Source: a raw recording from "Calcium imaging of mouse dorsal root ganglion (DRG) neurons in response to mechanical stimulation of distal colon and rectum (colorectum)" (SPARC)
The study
The authors remove mouse colorectum with its spinal nerves and DRGs still attached, stimulate the colorectum mechanically (distension, mucosal shear) and chemically, and record which sensory neurons respond and in which ganglia.

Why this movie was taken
It is one of many recordings covering ganglia, mice and stimuli. It shows the T13 DRG of a male mouse (25.8 weeks, saline group). Per the file name, the stimulus is mucosal shear, fluid flow along the colorectal lining; onset times are not recorded. VGLUT2 sensory neurons express GCaMP6f (brighter when calcium rises); widefield, live ex vivo. Only a small share of a ganglion's neurons serve the colon. Top: fluorescence, reduced in size. Bottom: the same field, aligned, showing each spot's rise over baseline relative to its surroundings (black none, white 4%), lightly smoothed in space and time. It hides field-wide changes; focus shifts, movement or debris can light it up, and rings or crescents are probably dust on the optics. 175 frames, one in 12 of 2100, about 35 s (timed from the mouse's other recordings), so brief events can be missed. Scale unknown.

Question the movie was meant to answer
Do any neurons in this ganglion change calcium during the recording, and if so where and when?

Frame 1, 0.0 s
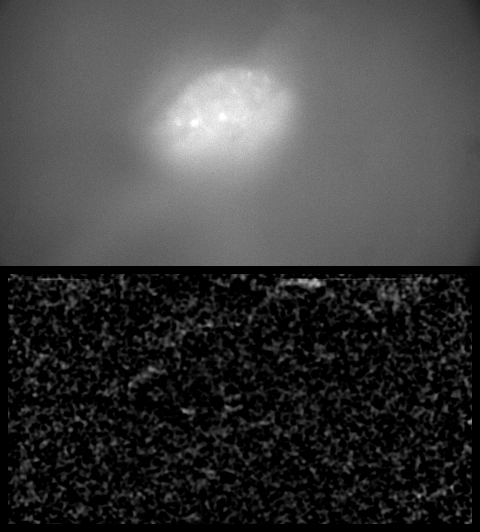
The T13 dorsal root ganglion houses the cell bodies of sensory neurons, whose single axon splits into one branch to the periphery and one to the spinal cord. Most VGLUT2 neurons here should serve skin, muscle and other targets; in mice, the few that supply the colorectum typically reach it through the lumbar splanchnic nerves. Shear on the lining should open mechanically gated channels in their endings, directly or through signals from the epithelium. If spikes travel back and invade the soma, voltage-gated calcium channels open and GCaMP6f brightens within a fraction of a second, then fades as calcium is pumped out and bound. The experiment asks which somata do this.

For now the ganglion looks quiet. It glows as one oval mass, with faint tissue, probably root and nerve, leaving both ends, because widefield light blends neurons at many depths. Three compact somata stand out, which may reflect high GCaMP6f expression, a shallow position or raised resting calcium; steady brightness alone is not firing. The rise map shows no convincing soma-sized increase in the ganglion. The short arcs near the bright cells fit slight tissue movement, and the strongest patch lies outside the ganglion, so it is unlikely to be neuronal.

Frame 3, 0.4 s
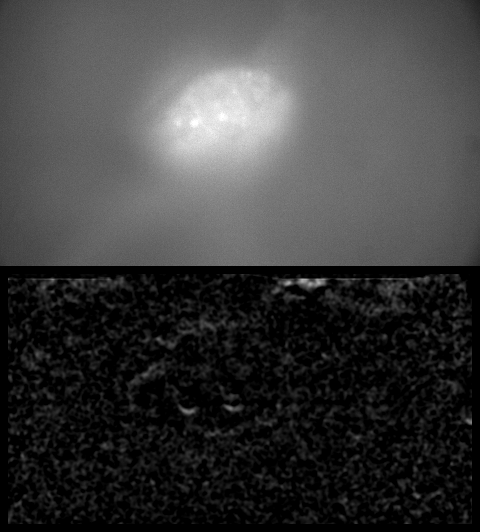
The ganglion still shows no convincing neuronal response over these 0.4 s. The brightest somata keep about the same brightness, and no compact, soma-filling rise appears among their neighbours. If several spikes had invaded one of these cell bodies, calcium entry should have brightened GCaMP6f across the soma within this time, although a single spike or a deep, blurred cell could go unseen.

The two arcs near the bright cells are now clearer, but they stay thin, in place and curved the same way. Calcium entering a neuron would spread through its cytoplasm rather than stay in such matching crescents. My earlier note favoured tissue movement, but dust on the optics fits at least as well. The faint band at the ganglion's margin and the patch outside it also persist, without the rise and decay of a spike-driven signal. A quiet start says little about shear sensitivity, since flow may not have begun.

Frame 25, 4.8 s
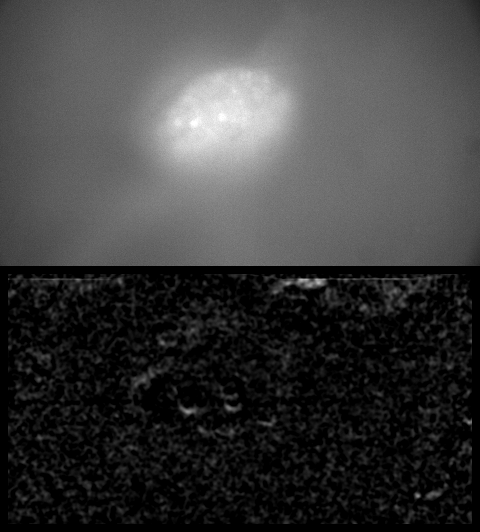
The ganglion stays quiet for another 4.4 s: no VGLUT2 soma shows a compact, cell-filling rise that builds and decays, and the three bright cells hold their brightness. A neuron firing a sustained train should have accumulated enough calcium to stand out over this time. Isolated spikes could still be missed, because GCaMP6f may report them only weakly in large, blurred somata.

The band along one margin of the ganglion strengthens and weakens without settling into a single cell. This fits a slight shift of tissue or focus at a steep brightness edge better than many neurons firing together. The two crescents persist and now look more like parts of rings. They lie beside the bright somata rather than on them, which further favours dust over calcium, or over movement of those cells. Either shear has not begun, or it has not driven detectable firing in the neurons visible here.

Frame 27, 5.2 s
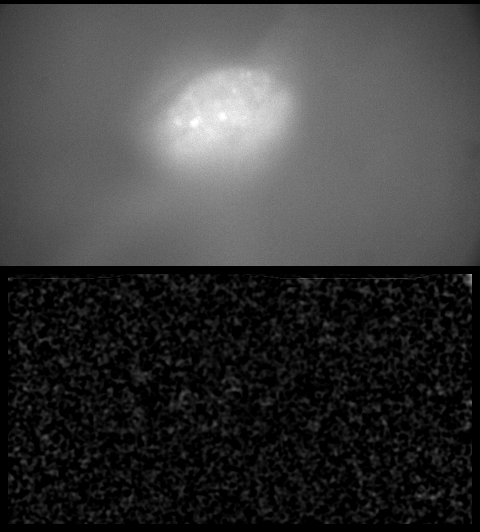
The ganglion appears to have been physically shifted, while its neurons stay quiet. The crescents beside the bright somata, the band at the ganglion's margin and the patch outside it all fade together within about 0.4 s, just as an empty strip at the field's edge shows that the frame had to be realigned. Calcium clearance would not end at once in separate neurons and in non-neuronal tissue, and GCaMP6f signals in large sensory somata usually decay over longer times. I earlier favoured dust over movement for the crescents; movement must now be part of the explanation, perhaps by changing where dust or focus falls on the tissue.

The cause is unknown: fluid starting to flow, a colorectal contraction tugging on the attached nerve, or a bump to the bath are all possible. No VGLUT2 soma brightens as a compact whole after the shift, and the three bright cells persist, so the jolt has not yet evoked detectable firing.

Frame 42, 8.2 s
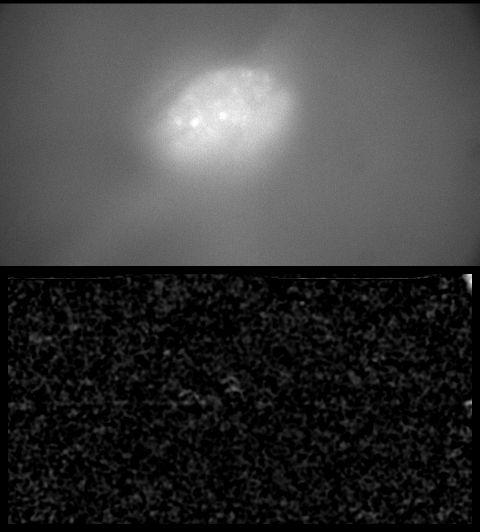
The ganglion stays in its shifted position for the next 3 s, and its neurons remain quiet. No VGLUT2 soma brightens as a compact whole, and the three bright cells hold steady. If the jolt had evoked a burst of spikes in a visible neuron, calcium entry should have raised GCaMP6f within a fraction of a second and decayed slowly enough to span several of these frames.

The crescents near the bright somata do not return to their old state. From about 5.4 s weaker arcs replace them on the opposite, upper sides of the same small rings, curving the other way, and then hold steady. Calcium in a soma would not flip from one side to the other, whereas dust fixed in the optics would do this when the tissue beneath it is displaced and stays displaced. The brightening at the far corner of the field lies well outside the ganglion, and is probably the dim image edge shifted by realignment. Something is therefore holding the ganglion in a new place, as a sustained pull on the attached nerve might, but the frames do not show what.

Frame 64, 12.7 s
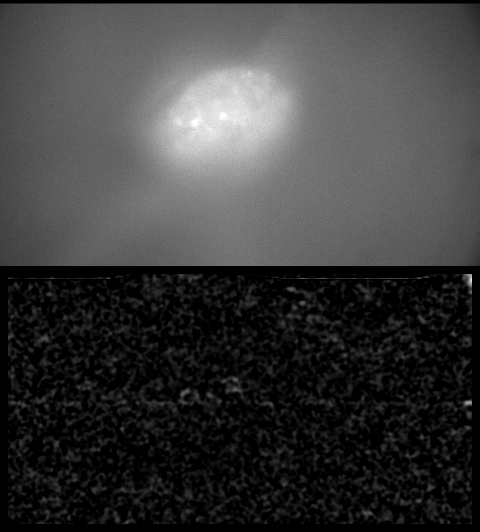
The ganglion's neurons still show no detectable firing over these 4.5 s. No VGLUT2 soma brightens as a compact whole, and the three bright cells hold steady. By now the neurons have gone more than 7 s since the jolt without a visible response, which makes a delayed, sustained discharge set off by it less likely in the cells this view resolves.

The crescents beside the bright somata wax and wane without a rise-and-decay course, and one now looks almost like a closed ring. Calcium in a firing neuron would fill its soma, so dust remains the better reading. Faint patches persist just outside the ganglion, near the root or nerve leaving it. Axons there could carry GCaMP6f, but such weak, unchanging spots more likely reflect dust or a small shift. The straight line crossing ganglion and background alike is probably a camera row, not an axon. Whether shear has begun is still unknown.

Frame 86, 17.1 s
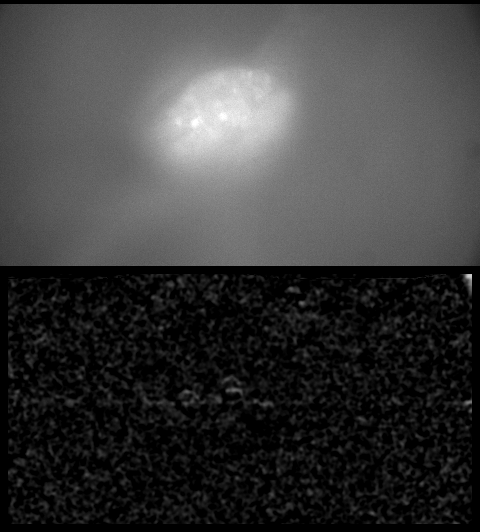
The ganglion's neurons remain without a convincing response for another 4.4 s. The three bright somata hold steady, and no other VGLUT2 soma fills in as a compact, brightening cell, so any spikes reaching the visible cell bodies are too few, or too blurred by depth, to register.

One faint candidate appears near the ganglion's margin, beside the bright somata, at about 15.7 to 16.3 s, and has largely gone by 17.1 s. A weak GCaMP6f transient could be that brief, but calcium should rise and fall within one fixed soma. This signal instead changes shape and place, from broken patches around a dark gap to a curved streak nearer the bright cells. A particle drifting in the bath, or a small tissue shift, probably explains it better. Drifting debris would imply moving bath fluid, but not that shear has reached the colorectal lining. The older crescents persist unchanged in kind.

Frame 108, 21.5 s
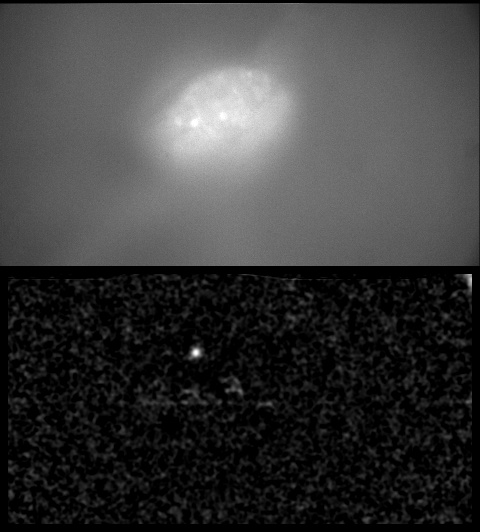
One VGLUT2 neuron near the ganglion's margin now appears to be firing, the first convincing calcium response in this recording. Its signal is absent at 18.5 s, clear by 19.3 s and still strong at 21.5 s. It stays in one place as a filled spot about as wide as the bright somata, but separate from them. Spikes invading the soma would open voltage-gated calcium channels, and GCaMP6f would report the rise throughout the cell. With no obvious fading over about 2 s, the neuron is probably still firing, although slow calcium clearance could also sustain the signal.

The older crescents do not change in step with it, which argues against a general tissue or focus shift; a particle settling there is possible but less likely. Its neighbours remain quiet, as expected if few T13 neurons serve the colon. Shear could be driving this cell, but without an onset time, spontaneous firing or another mechanical trigger remains possible.

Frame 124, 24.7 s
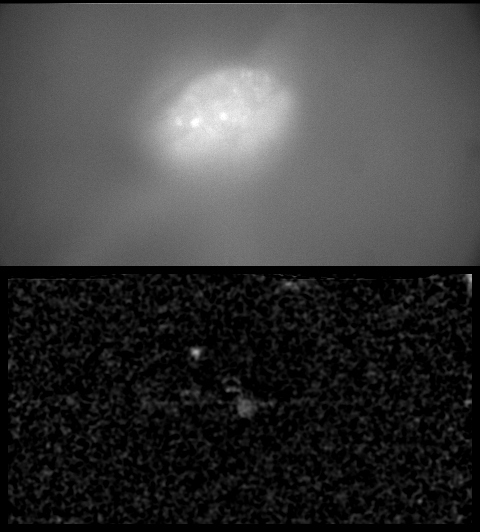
A second VGLUT2 neuron is probably starting to respond while the first steps down to a lower level of activity. The first cell's signal stays fixed and filled and holds near 3% above its surroundings until about 22.9 s. It then loses roughly a quarter within 0.6 s and settles near 2% through 24.7 s. Stopping altogether should have let pumps and buffers carry calcium toward baseline, so a lower but continuing firing rate fits this step better. In other recordings from mouse DRG, single spikes merge above about 4 Hz and GCaMP6f level then gives only a qualitative guide to rate (PMC6513768). The fixed position and graded step make a settled particle less likely than before.

The new signal emerges deeper inside the ganglion's outline at about 22.9 to 23.1 s, reaches about 1% by 23.9 s and roughly holds there to 24.7 s. It is a filled, rounded patch about twice as wide as the first and dimmer, perhaps because this soma is larger or lies deeper, where widefield light blurs it. The climb over about a second would fit calcium accumulating over repeated spikes, though a local focus change is not excluded. The opposite trends argue against one shared tissue shift. If shear drives both cells, they differ in timing, but the unknown onset leaves this open.

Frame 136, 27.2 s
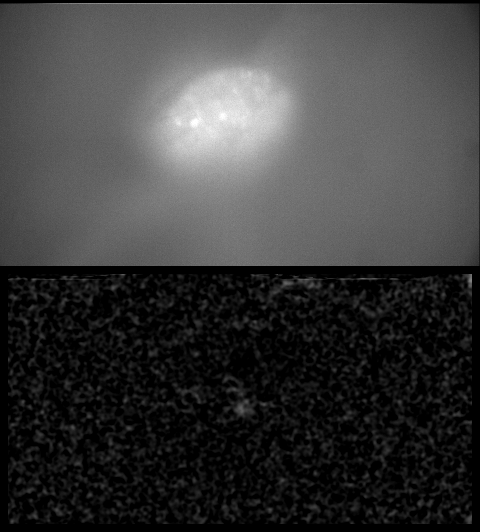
The first VGLUT2 neuron has almost returned to baseline, and the second has peaked and begun to recover. The first cell holds its lower level until about 25.3 s, halves by 25.9 s, and at 27.2 s is only just above the noise, more than 8 s after it began to brighten. The late, quick fall suggests that spiking continued at a reduced rate until about 25 s and then stopped, leaving pumps and buffers to clear the soma. A settled particle lifting away should not leave in two steps followed by a tail, so a neuronal signal is much the better reading.

The second cell climbs again after 24.7 s, is strongest around 25.5 to 25.9 s, and then fades in place. At 27.2 s it still keeps more than half of its peak rise, so it is far from recovered. Rise and partial decay in one filled spot strengthen the neuronal reading, while the nearby crescents persist. The cells rise and fall at different times, which suggests separate inputs, thresholds or adaptation, but whether shear has stopped is unknown.

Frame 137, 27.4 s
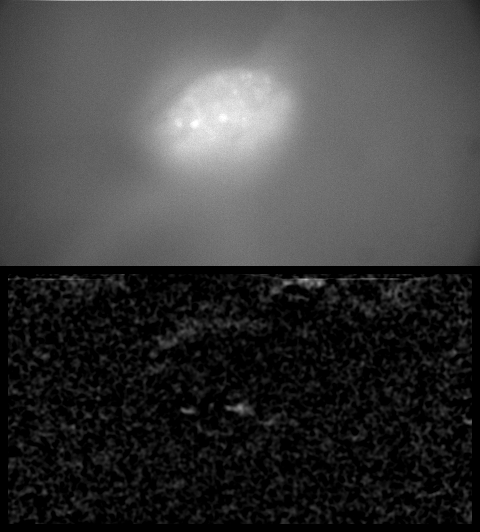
The ganglion has abruptly moved back toward the position it held before 5.2 s, and this movement, rather than new firing, best explains the changes over 0.2 s. The empty strip left by realignment disappears. At the same moment the crescents jump back to the lower sides of their rings, the band lights up again along the ganglion's margin, and the patch outside the ganglion strengthens. Neurons and non-neuronal background would not gain calcium in step, but reversing a displacement would change all of them at once, just as its start did. The ganglion was therefore held displaced for about 22 s, as a sustained pull on the attached nerve would do. Flow through the colorectum is a plausible source, but it is not visible here.

The second neuron's signal seems to stretch into a sideways streak because the returning crescent overlaps one side of it. The cell itself changes little and stays above baseline, so there is no sign of renewed spiking. The first neuron is at or near baseline.

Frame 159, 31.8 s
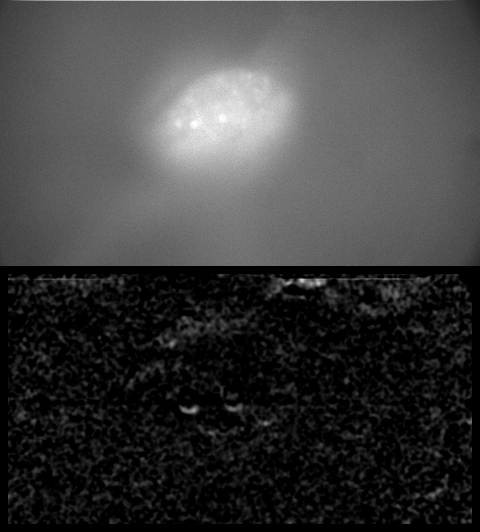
The second neuron has not finished recovering. After its fall from the peak, its calcium levels off at about half the peak rise and stays there through 31.8 s, while no other VGLUT2 soma begins a detectable response. The persistent crescent overlaps one side of the cell and disguises this. When the ganglion is compared with its first seconds, when tissue and dust were similarly aligned, the crescents largely cancel and a filled, rounded spot about 1% above baseline remains in the same place. A plateau this long fits continued firing at a low rate, or slow release of calcium stored during the bout; the frames cannot separate these. There is no second peak.

This comparison makes the cell a firmer neuronal candidate than its position beside a dust ring first suggested. The first neuron stays at baseline, so the two cells recover on very different schedules. The crescents, the margin band and the patch outside the ganglion persist without decaying, as dust over displaced tissue would, but a calcium transient would not. If the ganglion's return at 27.4 s marked the end of a stimulus, the second neuron outlasted it, but that timing remains a guess.

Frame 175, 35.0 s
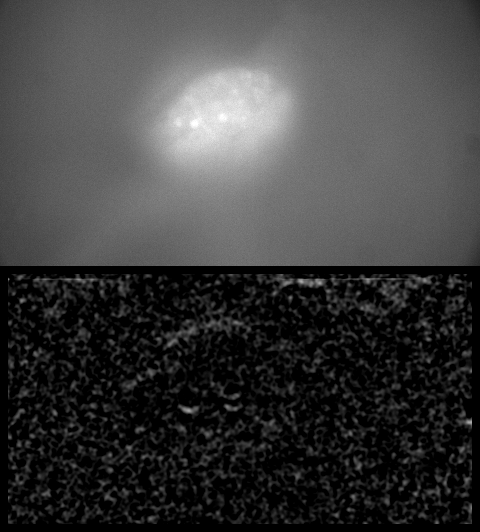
The second neuron finally declines toward baseline, and the ganglion ends the recording nearly quiet. Its plateau of about 1% lasts to roughly 32.8 s, then drops to about 0.7% and, over the last second or so, about 0.5%. The ganglion stays in much the same position during this fall, so movement does not explain it; low-rate firing that stops, or stored calcium finally cleared, would. The first neuron stays at baseline and does not repeat its bout, and no other VGLUT2 soma brightens as a compact whole. Any remaining input is too weak to drive detectable firing, the endings have adapted, or the trigger has stopped.

The crescents and the margin band hold their strength to the end, and the patch outside the ganglion weakens only slightly, as expected of dust over tissue that has stayed put. The coarser grain at 35.0 s probably reflects less smoothing at the recording's end.

Overall, one neuron near the margin probably fired from about 19 to 25 s, its calcium clearing by about 27 s, and a deeper one responded from about 23 s with a slow tail lasting beyond 32 s. So few responders would suit sparse colonic innervation at T13, but without an onset time shear cannot be named as the cause.

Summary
DRG sensory neurons carry signals from peripheral endings toward the spinal cord. When spikes invade the soma, calcium enters through voltage-gated channels and GCaMP6f brightens; pumps and buffers then clear it. Shear is expected to excite only a few of the neurons serving the colorectum. Most splanchnic colorectal afferents, the kind found at T13, are reported to be high-threshold (PMC12401814).

The ganglion was quiet until about 18.5 s, and its three bright somata held steady throughout. One VGLUT2 neuron near the margin then brightened to about 3% above its surroundings, stepped down to about 2% at 23 to 23.5 s, fell quickly after 25.3 s and was back at baseline soon after 27.2 s. A second, broader and perhaps deeper neuron appeared at about 23 s, peaked at 25.5 to 25.9 s, then held about half its peak rise until nearly 33 s before declining. Neither began a second bout.

The ganglion was displaced from 5.2 s until it moved back at 27.4 s. During that time the crescents marked the upper sides of small rings, and before and after it the lower sides. This fits dust in the optics with tissue moving beneath it, not calcium; the same crescents occur at the same places in other recordings.

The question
Yes for two neurons, though not for the cause. The neuron near the margin changed calcium from about 19 to 27 s, clearest from 19.3 to 25.1 s. A deeper neuron responded from about 23 s, clearest at 25.5 to 25.9 s, with a tail past 32 s that a dust crescent partly hides. No other soma responded convincingly; the crescents, margin band and patches outside the ganglion are not evidence of firing. Brief, deep or field-wide responses could be missed.

Other recordings of this ganglion make shear doubtful as the first neuron's trigger. The same soma fired again in a second shear recording, but only from about 33.6 s. It was already bright at the first frame of one distension recording, until about 9 s, and showed no clear response in another. Returning in one fixed soma confirms a neuron rather than debris, but its bouts keep no constant relation to the stimulus, so it may fire spontaneously. The second neuron responded in none of those three.

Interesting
1. The ganglion's displacement may record the stimulus. In the two distension recordings the ganglion moves in four separate episodes of about 5 s, as four pressure steps would produce; here it stays displaced for about 22 s, which may be the flow period. On that reading the first neuron fired about 13.5 s after onset and the second outlasted the flow. Confidence is high for the movement, moderate for the link. Time-stamped flow, filmed together with the colon, would test it.

2. The two neurons recovered differently: one stepped down and cleared within about 2 s, the other kept half its rise for more than 5 s. This could mean continued low-rate firing or slow release of stored calcium. Confidence is high that the tail exists and low for its cause. Recording spikes from that soma, or blocking mitochondrial calcium uptake, would separate these.

3. The first neuron fires in bouts lasting seconds under different stimuli. It could be spontaneously active, supply another target, or respond to tension on the nerve. Confidence is moderate that it is not locked to shear, low for the source. Long recordings without any stimulus, then local anaesthetic on the colonic nerve, would show where the spikes begin.

